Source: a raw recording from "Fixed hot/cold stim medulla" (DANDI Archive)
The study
The authors image calcium in the medulla (hindbrain) of live larval zebrafish by two-photon microscopy while the water flowing past is warmed and cooled, to ask how medulla neurons represent hot and cold.

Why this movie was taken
It is one of many optical planes, each recorded during its own run of the same roughly 18 min temperature sequence; it was not chosen for what it shows. The larva is 6 days old, nac -/-; Elavl3-H2B:GCaMP6s. The indicator is in neuronal nuclei: each small spot is a nucleus, brighter when its neuron is active. One grey panel, 0-1068 s, 171 frames, each a 6.3 s average of 15 raw frames, so fast events are blurred. Pixels 0.893 µm (field about 400 µm); smoothed, fixed contrast, no motion or bleaching correction; focus may drift, and the picture may be rotated or mirrored. The field may include neighbouring regions. Approximate temperatures: 24.6 °C to 27 s; 18.4 at 77 s; 25.1 at 103 s; 24.0 at 136 s; 30.5 at 160 s; 28.7 at 195 s; 33.6 at 215 s; about 32.3 from 251-318 s; 18.0 from 413-496 s; about 25 from 539-626 s; 32 from 660-733 s; 25.5 at 804 s; 24.2 at 865 s; 18 from 920-969 s; 29 from 1007-1024 s; 25.2 at 1051 s; 29.9 at 1068 s.

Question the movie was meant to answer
Does nuclear calcium fluorescence change with water temperature in this plane, and if so, where and when?

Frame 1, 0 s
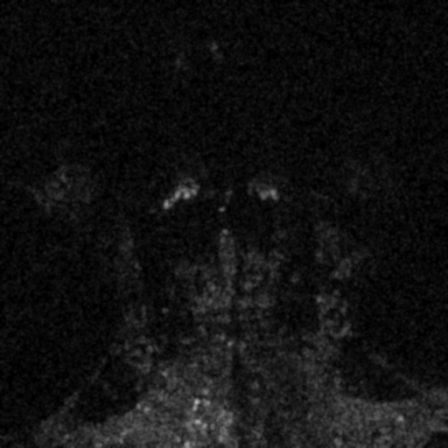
This is the hindbrain of a living 6-day-old larval zebrafish, with an indicator in neuronal nuclei that brightens as calcium rises during spiking. In work on other larvae, trigeminal sensory neurons innervating the head skin report warming and cooling to the hindbrain. Medullary neurons there transform this input, some following temperature level and others its change, and help adjust swimming so that the fish avoids harmful heat or cold. The sequence will probe this with cooling to 18 °C, warming to about 33 °C and repeated swings, separating sustained from transient responses. Nuclear calcium rises and decays over seconds, so these averages suit slow signals, not single spikes.

The fish is now at its starting 24.6 °C. In a more dorsal plane of this fish the layered midbrain tectum lies at the broad end, so the broad tissue is rostral (rostral hindbrain or ventral midbrain) and the narrow end is caudal medulla. Most nuclei are dim: loose groups flank the midline, with columns farther to each side. Two paired clusters caudal to the midline column and a few nuclei in the broad tissue are brighter. Paired cells near the midline of the caudal medulla could be inferior olive, but nothing here identifies them. One frame cannot separate ongoing firing from high indicator expression or better focus, so this serves as the baseline; temperature responses cannot yet be judged.

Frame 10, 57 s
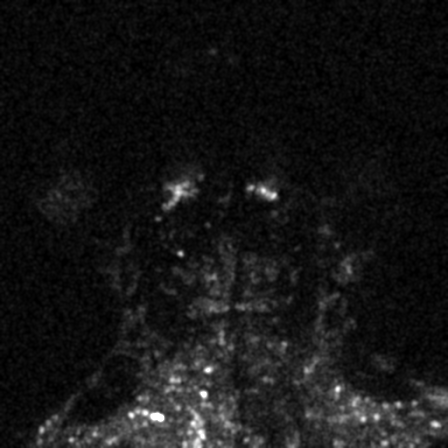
Cooling is now under way, with the water falling from 24.6 °C after 27 s to probably about 21 °C, and a subset of neurons is raising its calcium. In the broad tissue opposite the paired clusters, scattered nuclei on both sides of the midline brighten from about 38 s and strengthen through 57 s, as does an isolated nucleus beside the midline groups from about 44 s. Many nuclei between the lateral columns change little, so a general effect of cold on the indicator is unlikely to explain the pattern. Cold-driven trigeminal input probably recruits these cells, but swimming or arousal could too.

Not all brightening tracks temperature: some midline-adjacent nuclei in the broad tissue peaked near 25 s, before cooling, suggesting ongoing activity. The paired clusters also began brightening early and continued during cooling, and the transverse bands sharpened by 13 s, probably through a focus shift. Whether the new responders follow cold itself or its rate of change remains open until the water rewarms.

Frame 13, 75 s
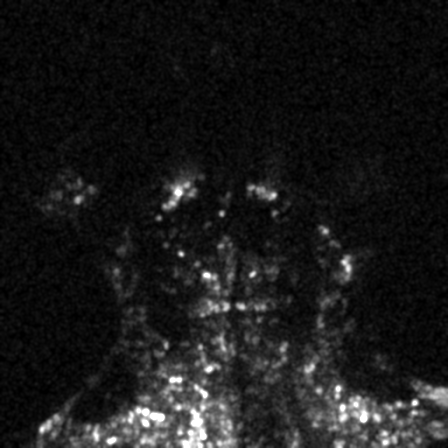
Cooling is recruiting more neurons as the water approaches its 18.4 °C low. In the broad tissue, many more nuclei on both sides brighten from 63 s, with large unresponsive areas between them. Beside the midline, a nucleus on one side rises from 63 s and a small group opposite from 69 s. One lateral cluster strengthens from 63 s, well ahead of its dimmer counterpart, and nuclei in the transverse bands brighten mainly by 75 s. These staggered onsets could reflect different cold thresholds, slow summation of trigeminal input, or swimming and arousal.

A rounded group beyond the lateral column, possibly a cranial sensory ganglion, changes from haze to distinct bright nuclei by 75 s; a focus shift may contribute, as other nuclei also look crisper. Beside the caudal medulla, it would be a vagal or lateral-line ganglion rather than the trigeminal. The paired clusters now diverge, one gaining a bright core while the other does not, so they are not a uniform cold readout. The isolated nucleus climbs to a peak near 69 s and slips slightly by 75 s, although the water is still cooling; a second nucleus about 14 µm away begins to rise. With temperature still falling, cold level and cooling rate remain inseparable.

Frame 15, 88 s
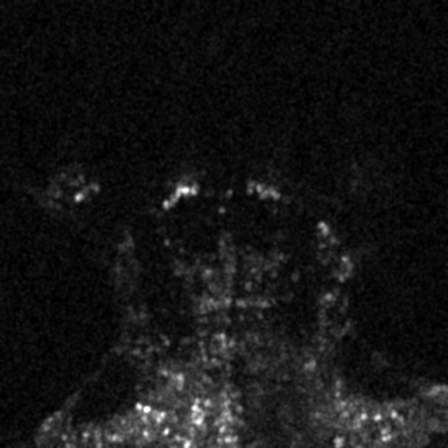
The cold response has turned over as the water leaves its 18.4 °C low at 77 s toward probably about 21 °C. By 82 s the isolated nucleus and the small groups beside the midline have dimmed while many surrounding nuclei stay crisp, so some of this is probably a real calcium fall. The isolated nucleus was brighter near 57 s, in water probably no colder than at 82 s. This weakens a simple cold-level code for it and favours sensitivity to falling temperature, though adaptation or a brief swim-related burst could look similar.

The latest recruits instead peak at 82 s, just after the minimum: the possible ganglion, one lateral column, the second nucleus near the isolated one, and a nucleus between the paired clusters and the midline column. They may need the deepest cold, or lag it because nuclear calcium is slow.

By 88 s the loss extends to these cells, the transverse bands and much of the broad tissue. Fine nuclear detail blurs there too, so a focus shift probably exaggerates this later drop. Yet a bright nucleus in the possible ganglion and parts of the paired clusters persist, so the loss is uneven. No population clearly switches on with rewarming yet.

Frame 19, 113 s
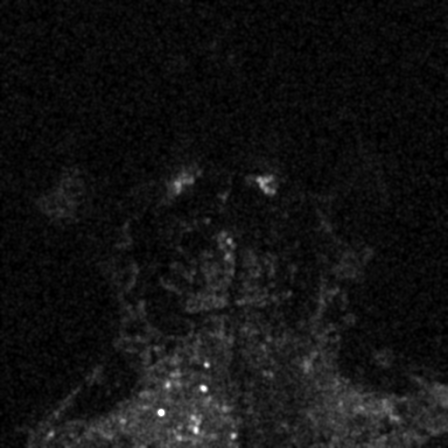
Rewarming to 25.1 °C at 103 s ends most of the cold-period activity. The possible ganglion loses its bright nuclei between 88 and 101 s, the brighter lateral cluster fades over the same period, and the broad tissue quietens on both sides by 107 s. A decline over seconds fits falling calcium as cold-driven input stops, with the slow nuclear indicator lagging behind the spikes. A focus change probably adds to the loss, as the surrounding tissue also looks hazier.

A few neurons are now bright as others quieten: one nucleus in the midline column at 107 s, joined by a second at 113 s, and several intense nuclei on one side of the broad tissue. They could be responding to warming, but the tissue moved. Around 107 s some nuclei appear as stacked repeats, and by 113 s the transverse bands and paired clusters have changed shape, so different cells may have entered the plane. The next warming, to 30.5 °C, will test them better.

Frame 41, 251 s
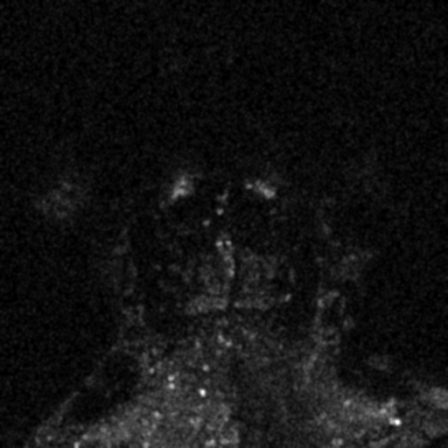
The medulla's response to warming is sparse, with brief and longer-lasting parts. A nucleus between the paired clusters and the midline column is clear by 157 s, near 30 °C, and two or three midline nuclei just rostral to the transverse bands by 182 s. All were inconspicuous at about 24-25 °C just before this warming and remain visible at 251 s (32.3 °C), so they may follow warmth itself, perhaps through sustained trigeminal drive.

A second population flashes. Midline-group nuclei, mostly on one side, light up at 163-170 s (about 30 °C), again at 207 s and more weakly at 220 s, each time losing much of the signal within one or two frames. Flashes this short in steadily warm water suggest swim-related or phasic bursts better than a temperature readout. Nuclei in the transverse bands brighten on one side by 207 s and on the other by 226 s, around the 33.9 °C peak, then fade by 251 s.

The paired clusters dim as the water warms, most deeply at 207-220 s, and recover by about 245 s although it is still above 32 °C. Heat or rapid warming could suppress them, but the tissue shifts through focus over the same period and recovers with them.

The earlier warming candidates fail their test: the midline-column nuclei are indistinct at 207-226 s, and several intense broad-tissue nuclei peak at 138 s, near 24 °C, then fade by 157 s.

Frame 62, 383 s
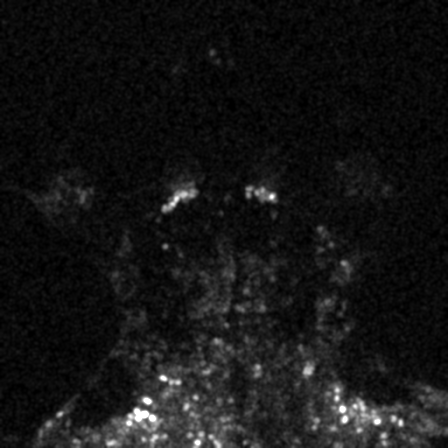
Cooling is recruiting a large population again, and this repeat makes a real temperature response more likely. In the broad tissue, clusters of nuclei on both sides of the midline brighten by 364 s and many more by 383 s, joined by the paired clusters, the possible ganglion and one lateral column. If cooling from 318 s was steady, the 364 s rise came near 25 °C, where this tissue was quiet after rewarming. That favours sensitivity to falling temperature or adaptation to heat over a fixed cold threshold, though sharper nuclei and altered bands suggest a focus shift also contributes.

The isolated nucleus of the first cooling shows only faintly, around 358 s near 26 °C, and subsides. The nucleus now brightening beside the midline groups is its neighbour, about 14 µm away, which answered late in the first cooling. Nearby cells therefore differ in their timing, and one cell's response differs between coolings.

The warm responders divide. A nucleus caudal to the midline column remains visible until about 320 s and is lost by 339 s, consistent with heat-sustained activity. Those just rostral to the bands faded by 295 s at steady heat, so my suggestion that they follow warmth itself now looks doubtful. A nucleus near one lateral column switches on by 276 s and persists through cooling, so its activity follows neither simply.

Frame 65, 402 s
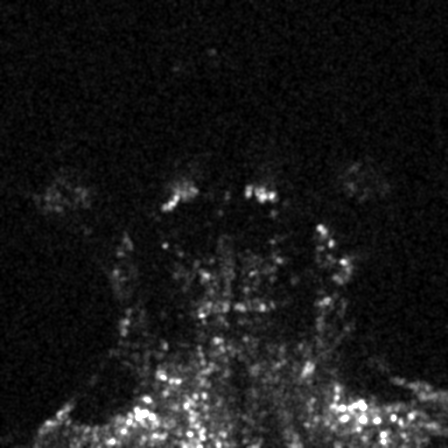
A second, later set of neurons is joining the cooling response as the water nears 18 °C, at roughly 21.5 °C by 390 s and 20 °C by 402 s if cooling is steady. Nuclei in one lateral column brighten from 390 s, as do one half of the transverse bands and a nucleus at the bands' other end. The rest of that half follows by 402 s, with nuclei beside the midline and, more weakly, the opposite lateral column. The first cooling showed the same order, broad tissue before lateral cluster and bands, with the later groups also rising near 19-20 °C. These neurons may therefore need deeper cold or longer trigeminal drive than the broad-tissue cells.

The earlier responders diverge. More broad-tissue nuclei join on both sides, and the neighbour of the isolated nucleus stays bright and is still rising at 402 s, but one pair near the midline fades by 396 s and part of one paired cluster weakens. Sharper detail by 402 s suggests refocusing adds to the gains. The 18 °C hold will test whether they last.

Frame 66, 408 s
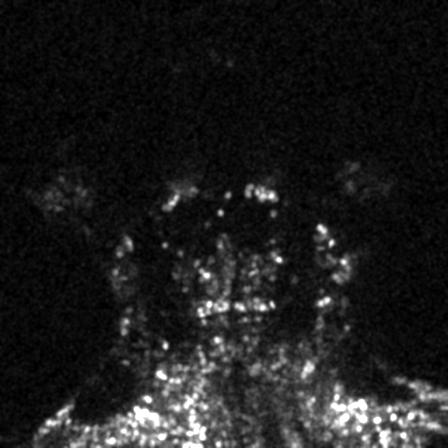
The late cooling response is spreading across the midline as the water nears 18 °C, at roughly 19 °C if cooling is steady. Nuclei along both halves of the transverse bands are now bright, where one half led at 390-402 s. A nucleus on each side beside the midline groups strengthens, as do a lateral nucleus at the caudal edge of the broad tissue and more broad-tissue cells. The near-symmetrical recruitment suggests cold drive reaching matched neurons on both sides, though a shared swim or arousal signal could do the same.

Nuclei keep their positions, and one paired cluster dims while the neighbour of the isolated nucleus holds steady and others brighten, so a uniform brightness change cannot explain this; a small focus shift may still contribute.

Two nuclei between the paired clusters and the midline column also brighten sharply. One lies about where the warm-period nucleus was lost by 339 s, and where a nucleus lit at the end of the first cooling. If it is the same cell, it is not purely heat-driven, and my heat-sustained reading weakens.

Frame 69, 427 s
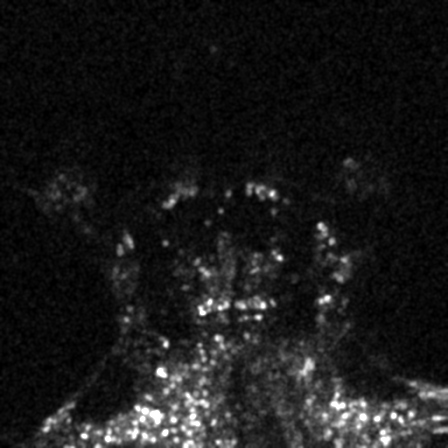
The medulla has reached the 18 °C plateau, about 14 s old by 427 s, and its cold response is starting to separate into transient and more lasting parts. Neurons along both halves of the transverse bands stay bright after cooling stops, as do the lateral nucleus at the caudal edge of the broad tissue and one nucleus beside the midline groups. They may follow cold level, though slow nuclear calcium decay could also carry their signal this far into the hold.

By contrast, the two nuclei between the paired clusters and the midline column weaken from 421 s, and the nucleus on the other side of the midline groups dims from 415 s. Their shorter activity fits sensitivity to falling temperature or rapid adaptation. One nucleus just rostral to the bands switches on strongly by 415 s and stays bright, so recruitment had not quite finished when cooling stopped.

Many broad-tissue neurons remain active, but detail on one side near the midline turns hazy, so a focus shift probably contributes to its apparent decline.

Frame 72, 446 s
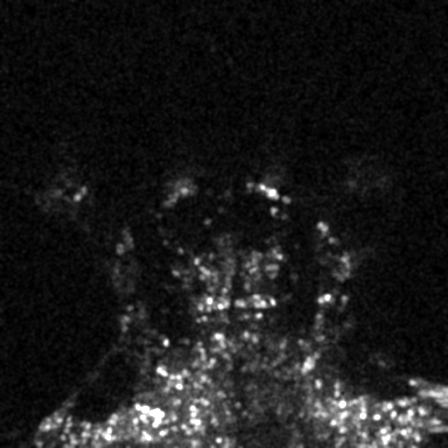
The medulla is 33 s into the 18 °C hold, and part of its cold response is clearly outlasting the cooling. Many nuclei in both halves of the transverse bands, the lateral nucleus at the caudal edge of the broad tissue and the nucleus just rostral to the bands remain bright through 446 s, although the bands have already lost some signal. Slow calcium decay alone is now a less likely explanation, so continuing cold-driven input or persistent firing probably maintains them.

Other neurons adapt: the neighbour of the isolated nucleus fades steadily to about a third of its 414 s signal by 446 s, which fits sensitivity to falling temperature or adaptation. The isolated nucleus itself does the opposite, creeping up again between 427 and 446 s at constant cold, so it cannot respond only to falling temperature. The nucleus still bright beside the midline groups at 427 s also dims, so my suggestion that it follows cold level weakens.

The possible ganglion loses most of its distinct nuclei while one small group brightens, and the paired clusters diverge again. Additional nuclei emerge in the midline groups and just rostral to one half of the bands, but some look striped, so movement or refocusing may reveal them rather than late recruitment.

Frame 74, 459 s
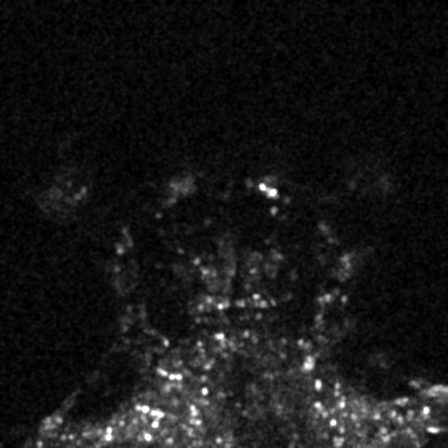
The cold response is waning in many neurons 46 s into the 18 °C hold, with no temperature change to account for it. Nuclei in both halves of the transverse bands, slowly declining since about 420 s in at least one half, drop more steeply from 452 s and are clearly weaker by 459 s, though several remain visible. The nucleus just rostral to the bands falls with them to less than half of its 446 s signal. The brighter lateral column, the possible ganglion and many midline and broad-tissue nuclei also lose signal. Slow adaptation of the cold-driven input or of the medullary neurons could cause this, so my reading of the bands as clearly sustained was too strong.

The decline is selective: a midline nucleus farther rostral, one band nucleus near the midline and two nuclei in one paired cluster stay bright while the other cluster loses its bright core. These persistent cells are now the better candidates for following cold level. A few broad-tissue nuclei near the midline even brighten by 459 s. However, fine detail has softened and tissue outlines have altered, so a focus shift probably exaggerates the losses and may reveal the newly bright cells.

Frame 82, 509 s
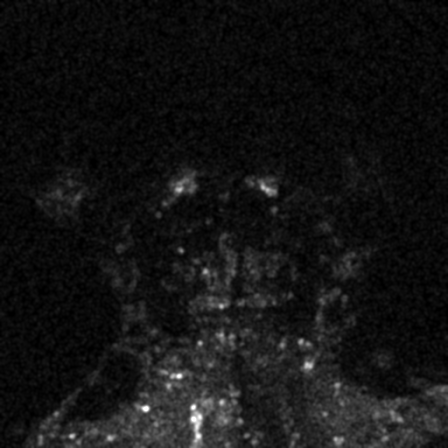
The medulla's cold response keeps decaying while the water stays at 18 °C, so much of it adapts before rewarming begins at 496 s. Many broad-tissue neurons on both sides lose signal between 465 and 477 s, and the transverse bands dim progressively to 490 s, leaving one clear nucleus near the midline. The lateral nucleus at the caudal edge of the broad tissue, bright at 446 s, drops by 465 s and is lost by 484 s, so it too adapts, about 50 s into the hold.

A minority outlasts this decline: two nuclei in one paired cluster, the midline nucleus rostral to the bands and a compact group at the broad tissue's opposite lateral edge stay bright through 490 s. The isolated nucleus even strengthens to about 502 s. Continued cold-driven input could maintain them. By 503-509 s, near 20 °C, the bright cluster pair weakens while its counterpart brightens, the midline nucleus fades and two bright nuclei flanking the midline in the broad tissue disappear. These changes fit cold cells switching off and possibly warming-sensitive cells switching on, but tissue there also changes shape and a streaked, stacked column appears near the midline, so movement is at least as likely.

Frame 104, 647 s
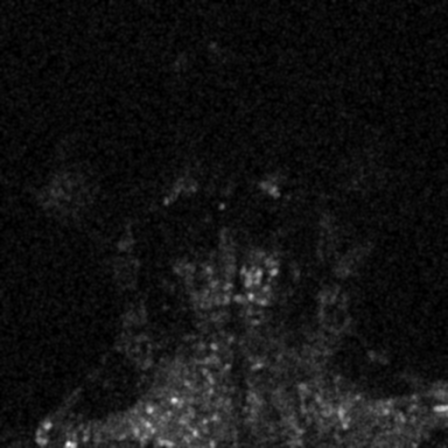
Warming now recruits a compact population in the midline groups, after the medulla spent the 25 °C hold mostly quiet. As the water rewarmed, the transverse bands and much of the broad tissue had already lost their distinct active nuclei by 534 s, and they stayed low to 622 s apart from scattered nuclei. Two midline-column nuclei brighten at 553-578 s without a temperature change, probably ongoing activity.

By 647 s, near 29 °C if warming is steady, many midline-group nuclei light up, more strongly on one side, with neighbours where the bands meet the midline and more broad-tissue nuclei. Much the same pattern flashed at 170 and 207 s in the first warming, though more weakly, and it hardly overlaps the midline cells lit in cold. The nucleus caudal to the midline column is also visible again, supporting a warming response there. Warm-driven trigeminal input could recruit them, as could swimming.

Both paired clusters, bright throughout the hold, dim from 634 s, which could mean heat suppresses them. But they and the bands change shape, as during the first warming, so tissue movement may be carrying the clusters partly out of the plane.

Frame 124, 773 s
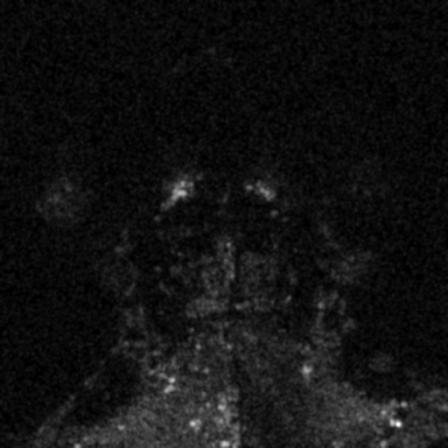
Warming again splits the medulla into brief and sustained responses. The midline-group burst of 647 s has already gone by 653 s although the water is still warming, and it returns more weakly at 659 s before fading by 666 s. The tissue sits at a similar focus throughout, so this is probably real activity, and its brevity suits swim-related or phasic bursts better than a signal of rising temperature. Two band nuclei, bright at 666-691 s, fade by 710 s while the heat continues, although the bands also change shape, so movement may contribute.

The nucleus caudal to the midline column stays visible through 729 s, weakens by 754 s and is lost by 773 s, near 28 °C if cooling is steady. Two midline nuclei just rostral to the bands also last through the hold and weaken with cooling. This repeats the first nucleus's loss during cooling, so both groups are again plausible heat-sustained cells, although those near the bands faded before cooling in the earlier hold.

The paired clusters recover partly by about 700 s, still at 32 °C, as the tissue returns to its earlier shape, and one brightens further by 773 s. Heat level alone therefore does not set their signal. Lateral nuclei at the caudal edge of the broad tissue also strengthen, but some were emerging at 729 s, before cooling began, so cold cannot explain their onset.

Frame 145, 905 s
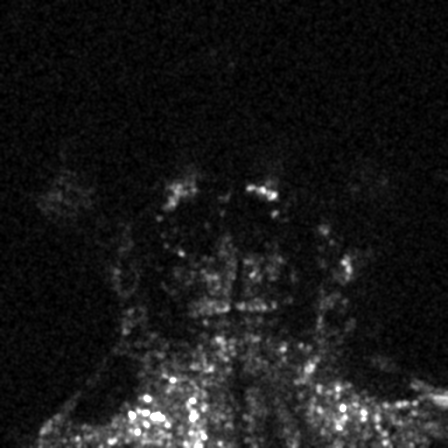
Cooling below baseline is recruiting the medulla's large cold-responsive population for a third time. Yet as the water fell from about 28 to 25.5 °C by 804 s, most broad-tissue, midline-group and band neurons stayed quiet, so falling temperature alone does not drive them. My earlier preference for that, or heat adaptation, over a cold threshold now looks too strong, although this descent was probably slower than the one before 364 s.

The isolated nucleus of the first cooling shows by 854 s, near 24.4 °C and before the faster cooling from 865 s, and strengthens to a peak near 898 s. It is again an early responder, but the slow drift before this cooling, or ongoing activity, may have started it. By 905 s, near 20 °C if cooling is steady, many broad-tissue neurons on both sides, both band halves, midline groups and one lateral cluster are bright, and the isolated nucleus's neighbour begins to rise. Trigeminal cold input probably drives this, perhaps with swimming. Sharper detail suggests refocusing adds to it.

One broad-tissue neuron follows another course, bright at most times from 817 to 861 s near 24-25 °C, lost by 873 s, bright again at 892-898 s and gone by 905 s, so it is intermittent rather than simply suppressed by cooling.

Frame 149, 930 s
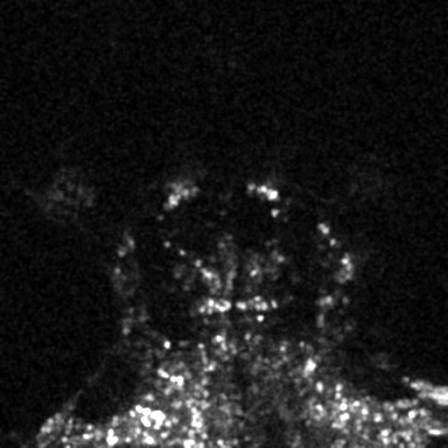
The late stage of the cold response is repeating as the water reaches its 18 °C hold at 920 s. Neurons in both halves of the transverse bands brighten progressively through 930 s. The nucleus just rostral to the bands shows faintly at 911 s, near 19 °C if cooling is steady, and is bright by 924 s. It switched on at a similar temperature in the previous deep cooling, so recruitment near 18-19 °C looks reproducible, probably through stronger or longer trigeminal cold input. Caudal nuclei of one lateral column strengthen from 911 s, and the opposite column follows weakly by 930 s. The lateral nucleus at the broad tissue's caudal edge, late in the previous cooling too, turns bright at 924 s.

The isolated nucleus dims by 923 s while these neurons rise, then partly recovers at 930 s, so it is early but not silenced by steady cold. Its neighbour climbs over the same interval, peaking around the start of the hold as it did before; the two cells keep different timing. A few broad-tissue nuclei also fade as neighbours brighten. Nuclei look crisper overall, so refocusing probably enhances some gains, but cannot easily explain the repeated order.

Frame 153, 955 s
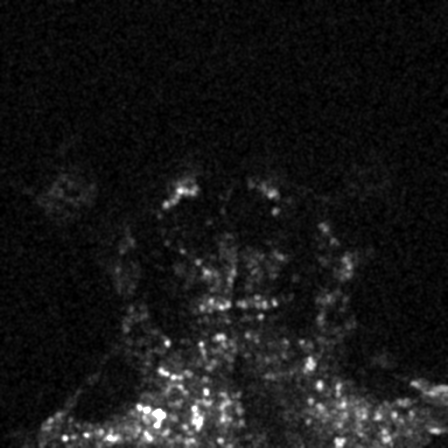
The medulla's late cold response is adapting again while the water stays at 18 °C. Neurons in both halves of the transverse bands remain bright to about 942-949 s, under half a minute into the hold, then weaken by 955 s, along with the caudal nuclei of the brighter lateral column and the nucleus just rostral to the bands. The same groups also faded during the previous hold without rewarming, so a decline after about half a minute now looks reproducible. Weakening trigeminal drive or adaptation of the medullary neurons could explain it. The neighbour of the isolated nucleus has faded to less than half, again as a transient responder.

The loss is selective: compact bright nuclei at the caudal edge of the broad tissue persist on both sides, as does a midline nucleus rostral to the bands. This is not yet proof that they follow cold level, because one of them, the lateral nucleus, lasted about this long in the previous hold before adapting. One paired cluster weakens from 942 s while the other keeps a bright core, and some broad-tissue nuclei near the midline strengthen. Softer detail across many groups by 955 s suggests a focus shift exaggerates the final drop.

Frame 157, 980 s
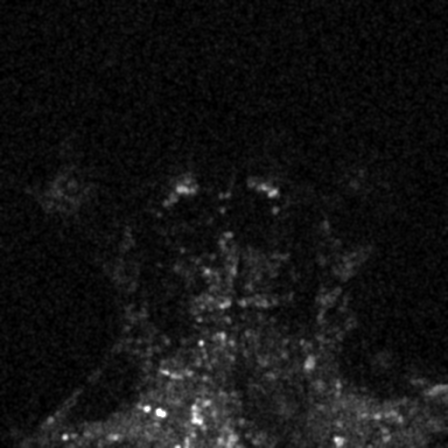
The cold response that survived most of the 18 °C hold is now fading just as rewarming begins, so adaptation and lost cold drive are hard to separate. Before the water warms at 969 s, the nucleus just rostral to the bands and the brighter lateral column fade by 967 s and the bands keep dimming, so adaptation explains this part better than warming.

Compact broad-tissue nuclei on both sides stay bright through 967 s. By 980 s several are weak or lost, as is the lateral nucleus at that tissue's caudal edge. The water has then reached only about 19 °C, and in the previous hold this lateral nucleus dropped after a similar time in steady cold, so its loss is no longer good evidence for cold-level coding. The midline nucleus rostral to the bands lasted through both holds and dims only now, which fits cold level better. A few intense nuclei remain, perhaps because nuclear calcium clears slowly or because they do not track cold. Hazier tissue suggests a focus shift adds to the drop.

Small nuclei between the paired clusters and the midline column, and at that column's caudal end, become clearer at 980 s. They may sense rising temperature, but refocusing is equally plausible.

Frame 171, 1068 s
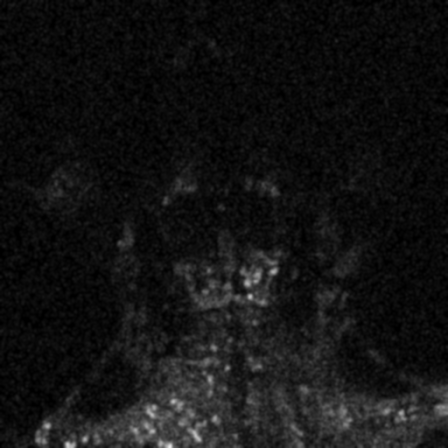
Warm water again recruits the medulla's midline groups, making theirs the best-repeated warm-period response here. The cold-period survivors end first: most intense broad-tissue nuclei left at 980 s are lost by 993 s, near 24 °C, as expected if cold drive had held their calcium up. Two nuclei between the paired clusters and midline column are bright at 1011 s; one dips at 1024 s and is bright again at 1030 s. A nucleus there also brightened during cooling near 408 s, so it may not signal one direction of change.

Midline-group neurons burst at 1024 s, at the end of a 17 s hold near 29 °C, are largely gone by 1030 s, and return at 1068 s near 30 °C, more strongly on the same side, with many broad-tissue nuclei. These single-frame bursts match those at 647 s and in the first warming, and one begins without rising temperature, so brief swim-related activity made likelier by warmth explains them at least as well as a temperature readout. The paired clusters dim over the same period, only one clearly at 1024 s, both at 1068 s. But the bands bend with each warming, so heat-linked tissue movement may account for much of that dimming.

